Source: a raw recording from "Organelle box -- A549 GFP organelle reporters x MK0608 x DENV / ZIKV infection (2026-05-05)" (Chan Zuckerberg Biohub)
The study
Live human lung adenocarcinoma A549 cells, each well with one GFP organelle marker and one mCherry virus reporter, are imaged with or without dengue (DENV) or Zika (ZIKV) infection, and with MK-0608, an inhibitor of viral genome replication, or its solvent DMSO.

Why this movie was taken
It is one of 16 fields of well C2, the uninfected, DMSO-only control; fields may overlap and are not independent replicates. Top left: GFP-TOMM20, mitochondrial outer membrane. Top right: label-free phase, one plane. Bottom left: mCherry pAL40, a DENV infection sensor; from general knowledge, such sensors are anchored in the endoplasmic reticulum and move to the nucleus when cut by viral protease. Bottom right: merge, GFP green, mCherry magenta. Spinning-disk confocal, 0.353 µm per pixel. Only 4 frames, at 0, 6, 12 and 18 h after the first, so cells can move, divide or detach unseen. GFP is a maximum projection that may miss part of the cells' depth. Fluorescence has fixed contrast and gamma 0.7; the brightest parts can saturate. Bleaching, drift and focus are uncorrected.

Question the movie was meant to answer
Without virus or antiviral, how do the mitochondria, the sensor signal and the cells look over 18 h, as a baseline for the other wells?

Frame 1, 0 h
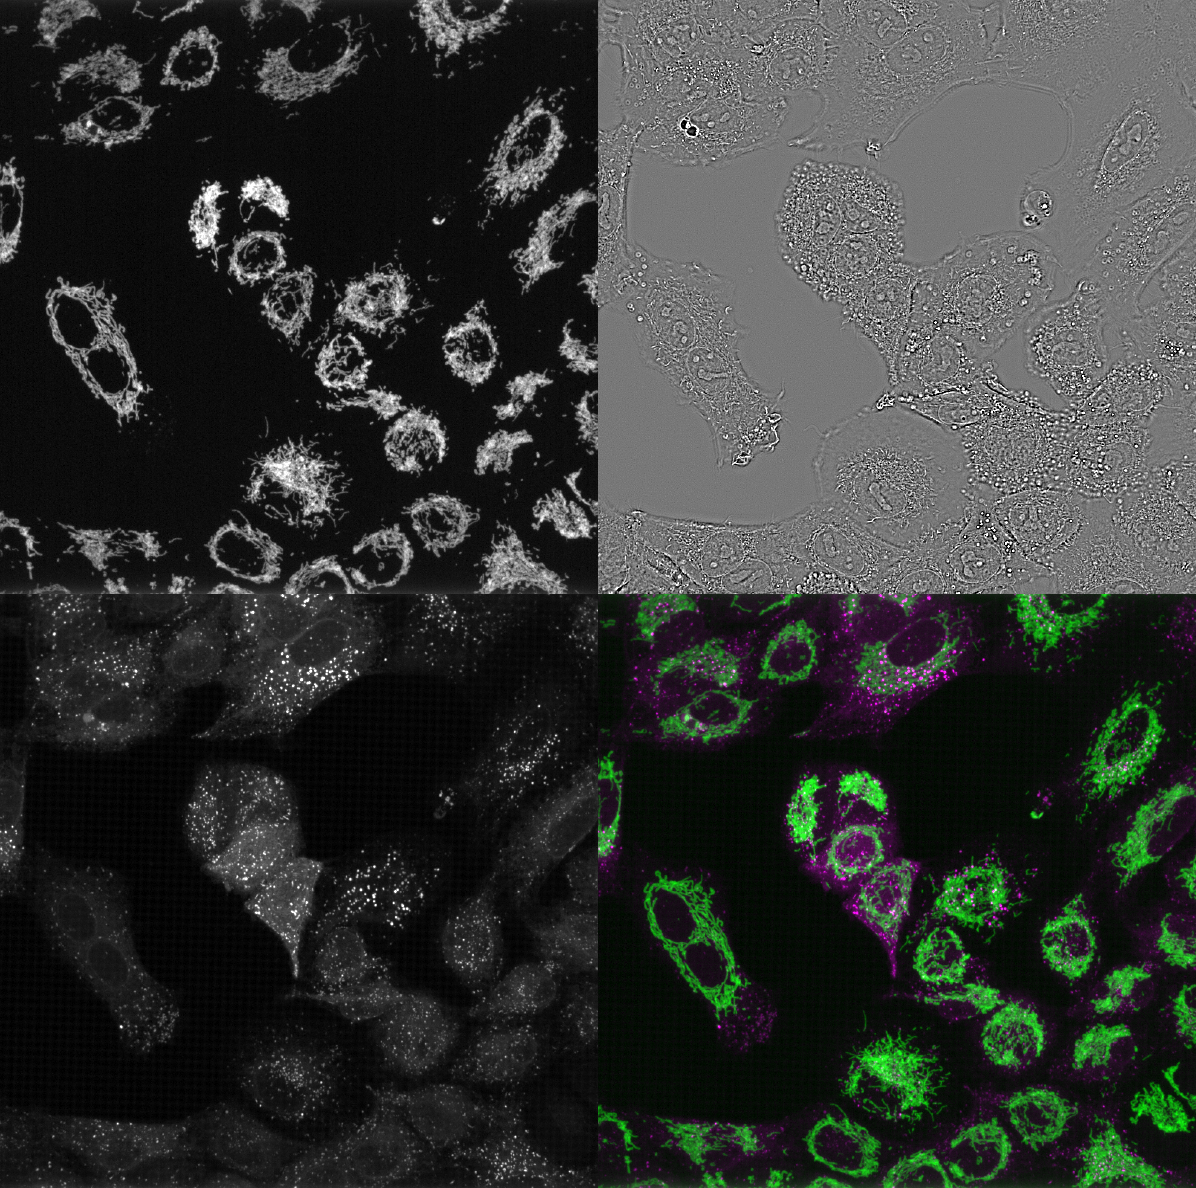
These A549 cells are uninfected lung epithelial-type cells carrying two reporters. TOMM20 marks the mitochondrial outer membrane, where proteins are imported and where fission and fusion machinery remodels the network. The DENV sensor should stay tethered to the ER until viral protease cuts it and frees mCherry to enter the nucleus. In other studies, flaviviruses remodel ER membranes and alter mitochondrial shape, so this well asks how much both vary without virus over 18 h.

The cells are attached and spread as a patchy, subconfluent sheet, with broad thin margins facing the open gaps. Most keep threadlike mitochondria in a cage around the nucleus, and one large flat cell sends them outward, probably along microtubules. Two nuclei share what looks like one mitochondrial network in the elongated cell at the gap, suggesting a binucleate cell, though two closely apposed cells are possible. Densely packed, blurred networks in smaller cells may reflect thickness rather than fragmentation.

Sensor level differs several-fold between neighbours. It forms a cytoplasmic haze plus bright puncta, perhaps lysosomes holding acid-resistant mCherry. Some nuclei are darker than their cytoplasm, but in the brighter clustered cells haze overlies the nucleus, so baseline nuclear signal is not zero. A small rounded body in the gap is probably a dying cell or fragment.

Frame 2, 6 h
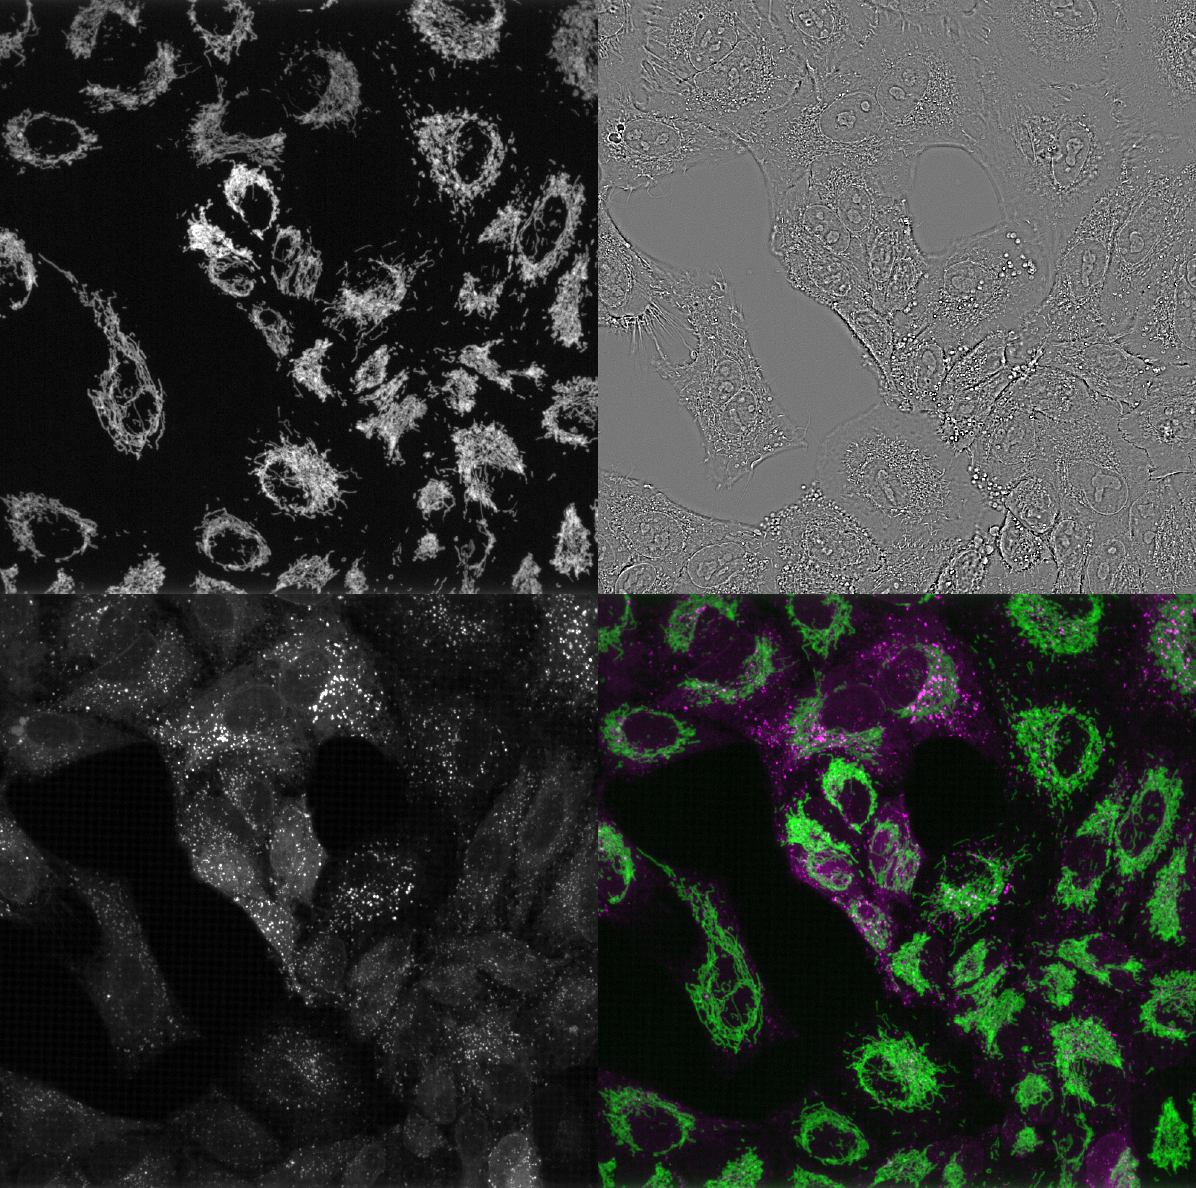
The sheet is closing its gaps by cell spreading and migration, and its cells are probably dividing. Upper cells have advanced to meet the central cluster, dividing the open space; gaps fall from about 20% to 13% of the field. The clustered cells have flattened so that their nuclei stand out in phase. Rac-driven lamellipodia probably power this, with actomyosin pulling edges inward. Straight fibres beside the elongated cell look like retraction fibres left by a withdrawing edge. The two sensor-bright cells of the island have become four, with four smaller networks and nuclei. No neighbour was that bright, so both probably divided unseen.

Mitochondria move with their cells and stay largely threadlike, though some cells hold shorter pieces. The elongated cell's two nuclei now sit closer together within one network that trails a long strand behind them, strengthening the binucleate reading. The large flat cell has barely moved, and its threads now outline the nucleus.

Sensor puncta persist, gathered beside nuclei in the upper cells, where a faint nuclear rim fits ER tethering. Most measured nuclei stay darker than their cytoplasm, but those of the four bright cells are now 1.2 to 1.4 times as bright as the haze around them. Without virus, some sensor or free mCherry may already reach these nuclei. The rounded body is gone, perhaps detached.

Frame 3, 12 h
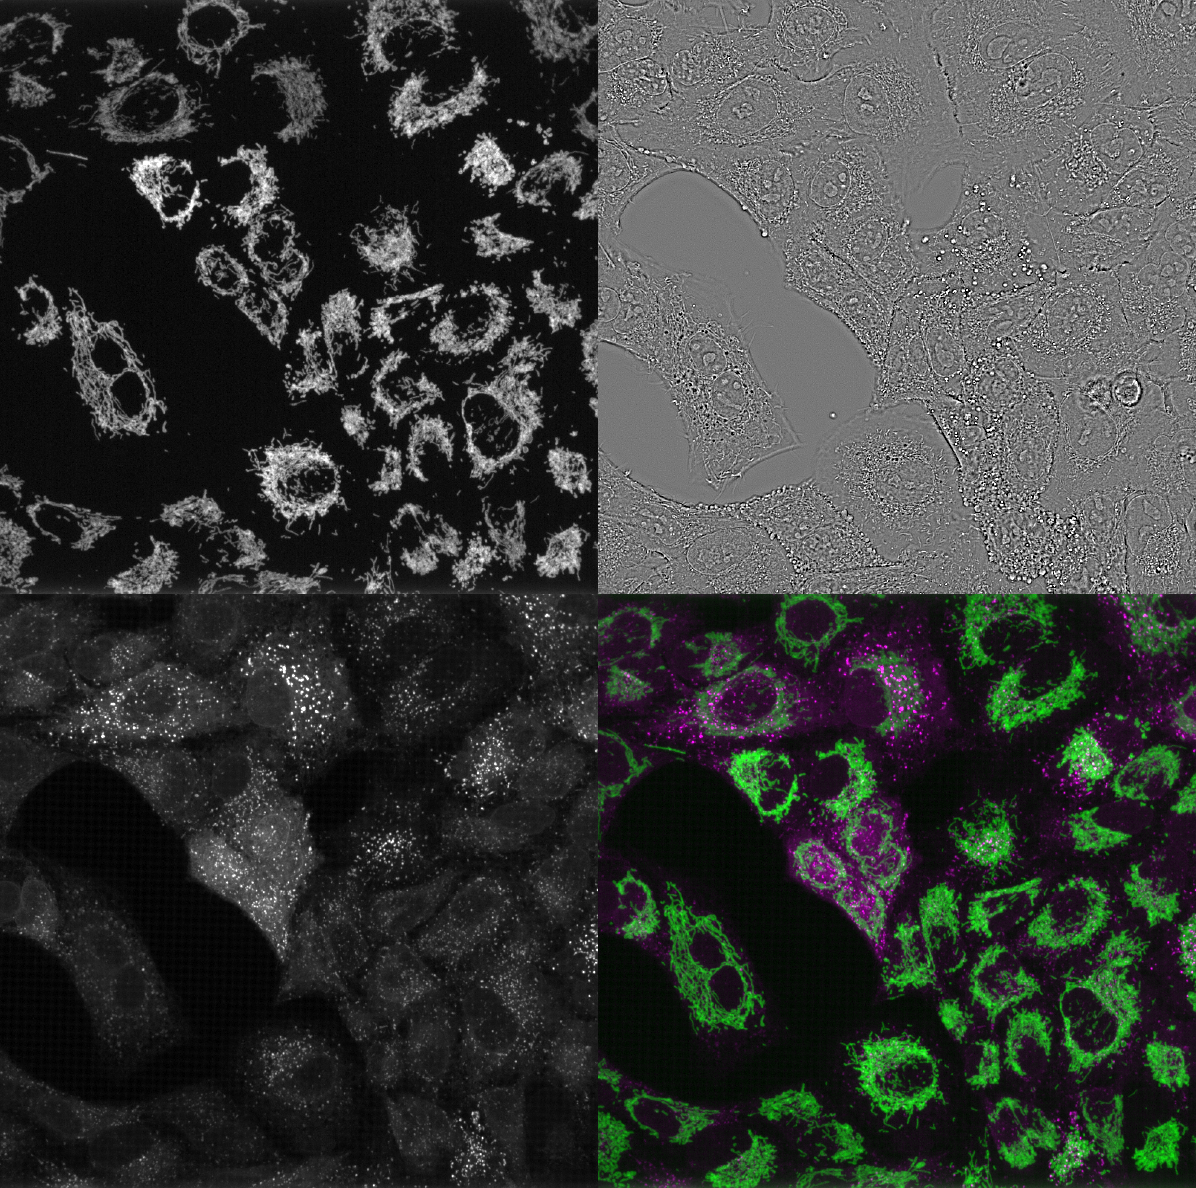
The sheet keeps closing over its gaps. The opening beside the central cluster has shrunk to a notch as cells advance from both sides. The large gap persists behind a smooth, arched edge, probably under actomyosin tension, but is nearly pinched in two by the elongated cell; open space is now about 10% of the field. The lower right looks more crowded, but no mitotic figure is evident, so arrivals and births cannot be separated there. The four sensor-bright cells of the cluster remain together, as expected of daughter pairs.

The elongated cell has shortened and drawn in its mitochondrial strand. One TOMM20 network still encloses two side-by-side nuclei, strongly supporting binucleation. Small dark round inclusions, about 20 of them, have appeared around its nuclei, possibly lipid droplets or vacuoles. Other networks remain mostly threadlike cages, with some short pieces, and the large flat cell has stayed in place. Two compact, refractile bodies on the sheet, the rounder one about 10 µm wide and so small for a mitotic cell, are probably dying cells or debris.

Sensor puncta still vary widely between cells. The bright cells' peak haze has risen by roughly a quarter, and their nuclei are 1.0 to 1.5 times as bright as the cytoplasm around them, against 0.6 to 0.8 in the binucleate and upper cells. Thick cytoplasm over the nucleus could contribute, but some free nuclear mCherry is likely; tagless mCherry enters nuclei in uninfected HeLa cells [PMC13399571]. Diffuse nuclear signal alone would therefore be weak evidence of infection.

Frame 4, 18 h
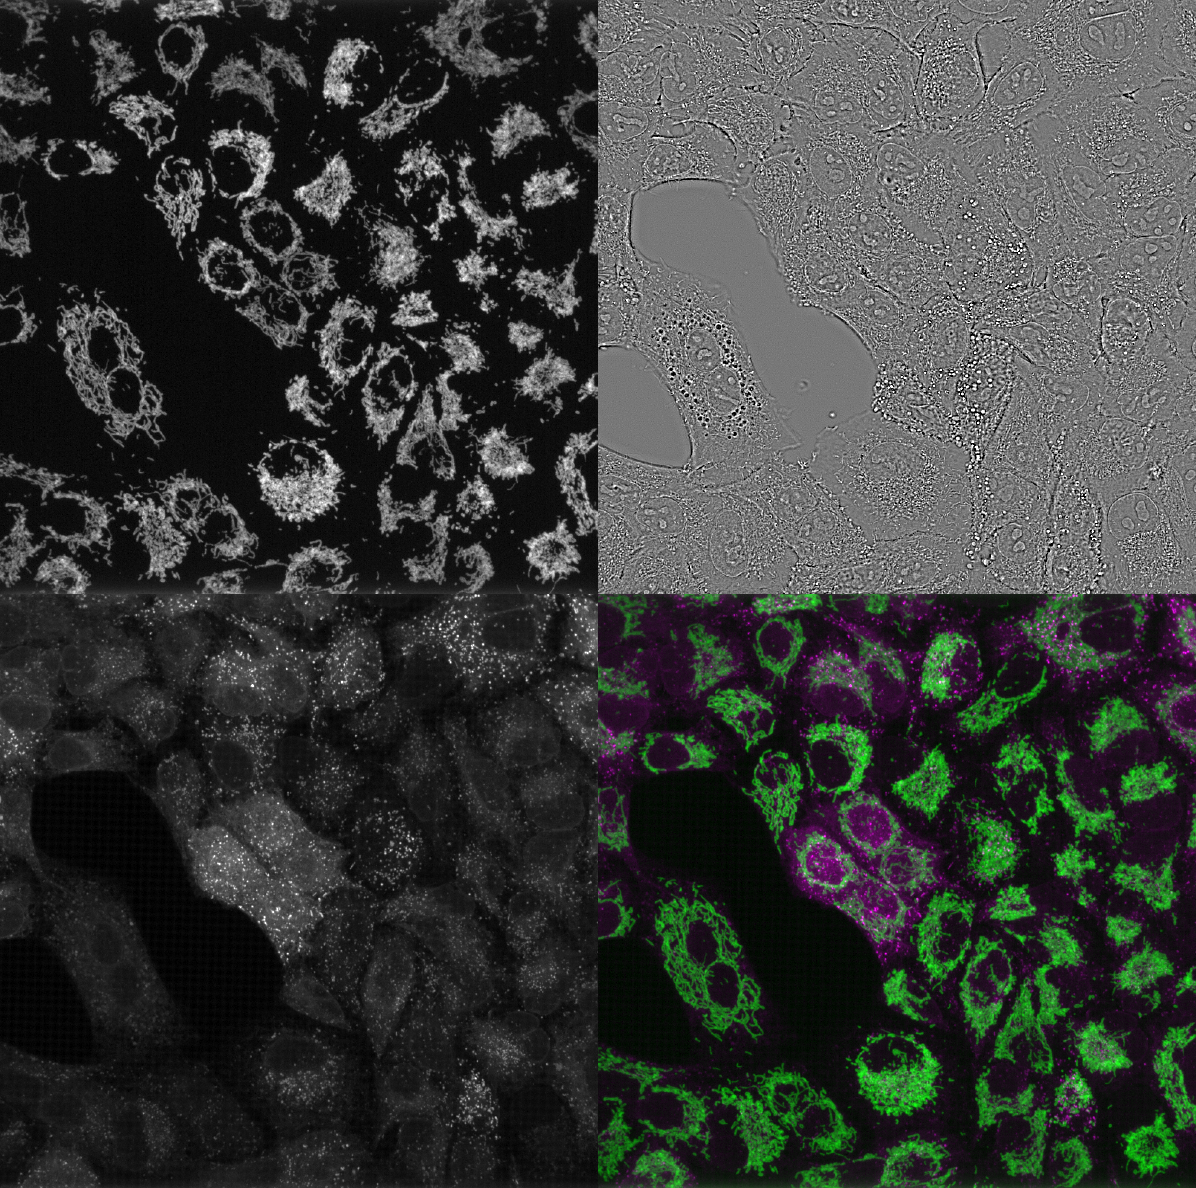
The cells have nearly completed their sheet: the notch beside the central cluster is filled, and the binucleate cell's lower edge meets the cells below, splitting the main gap into two openings that total about 8% of the field. More networks crowd the field. In the upper sheet, a puncta-rich cell with one large nucleus has given way to two cells with paired nuclei of roughly half its area and separate TOMM20 crescents, so it probably divided unseen, although two neighbours could have converged. The refractile bodies are gone, by detachment or drift.

Dark round inclusions now stand out around the binucleate cell's nuclei, about 60 against 20 six hours earlier, probably lipid droplets or vacuoles, though focus affects their contrast. Its mitochondria remain long but form a looser, looped mesh, and TOMM20 is dimmer at the inclusions than just beside them, so they may be pushing mitochondria aside. The large flat cell has shifted its mitochondria from a cage to a dense mass on one side of the nucleus, with its sensor puncta moving to the same side, which suggests that its perinuclear organelles were repositioned together. Its pieces look slightly shorter, but crowding and projection could explain that, and networks across the field are no more fragmented than before.

The cluster's nuclear-region haze persists, with nuclei 0.8 to 1.3 times their surroundings. Puncta have dimmed, most in the upper cells, perhaps through sharing between daughters, bleaching or focus. Infection effects must exceed this baseline variation in mitochondrial layout and sensor level.

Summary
Uninfected A549 cells enlarge and join their sheet by spreading, migrating and, very probably, dividing, carrying their mitochondria with them. At 0 h they form a patchy sheet around wide gaps. By 6 h the upper cells reach the central cluster, by 12 h the opening beside it is a notch, and by 18 h that notch is filled. Open space falls from about 20% to 13%, 10% and 8% of the field, and the remaining gap is split in two. The total length of TOMM20 threads in view rises by about half. No mitosis was caught, but two sensor-bright cells become four by 6 h, and one upper cell is probably replaced by two between 12 and 18 h. Another field of this well shows rounded pairs in late division at 6 and 18 h.

Most cells keep threadlike mitochondria around the nucleus, where fission, fusion and microtubule transport presumably set their layout. One binucleate cell draws out a long strand at 6 h, retracts it by 12 h and holds a looser, looped mesh at 18 h. A large flat cell stays put while its network goes from radiating threads to a dense mass beside the nucleus.

The sensor remains a cytoplasmic haze with puncta, possibly lysosomal, at levels that differ widely between cells; puncta dim by 18 h. Rounded bodies at 0 and 12 h suggest occasional death.

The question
The movie answers this partly. All four frames show a living, increasingly crowded sheet with mostly threadlike perinuclear mitochondria. Layout varies greatly between cells, but the networks show no field-wide fragmentation over 18 h. Most measured nuclei stay darker than their cytoplasm, at 0.6 to 0.9 times its signal. The bright cluster is the exception: its nuclei range from 0.8 to 1.5 times their surroundings, highest at 6 and 12 h, without virus. Neither nuclear brightness nor a nucleus-to-cytoplasm ratio alone would therefore identify infection. A change within each tracked cell, judged against uninfected cells of similar expression, would be safer; a related DENV reporter divides its nuclear signal by an ER marker in the same region [PMC9640912]. Four frames cannot give division, death or fission rates, and one field cannot give well-to-well variation. With no infected, MK-0608 or DMSO-free well here, it shows neither sensor responsiveness nor solvent effects.

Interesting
1. The binucleate cell accumulates dark round inclusions, about 20 at 12 h and 60 at 18 h, as its mitochondria become looped. At 18 h TOMM20 is dimmer at the inclusions than just beside them, so lipid droplets or vacuoles may be displacing the network. I am confident that the inclusions appear, less so about their identity, because focus alters phase contrast. Similar inclusions arise in another field of this well, so they are not unique to this cell. A neutral-lipid dye, a lysosome dye and phase z-stacks would separate the options.

2. The brightest sensor haze stays in one group of touching cells, two at 0 h and four from 6 h on, as if both divided and their daughters kept the high expression. These cells also lose nuclear exclusion, perhaps because abundant sensor is clipped by host proteases or outruns ER anchoring. I am fairly confident of the doubling; the cause of the nuclear signal is a guess. Imaging every 10 minutes with lineage tracking, plus a blot for cut sensor in sorted bright cells, would test it.

3. The large flat cell neither migrates nor visibly divides while its mitochondria and sensor puncta swing to the other side of the nucleus. It could be senescent or polyploid; confidence is low from one cell. DNA content, EdU uptake and senescence-associated β-galactosidase would test this, and volumetric TOMM20 imaging would show whether its slight shortening is real.

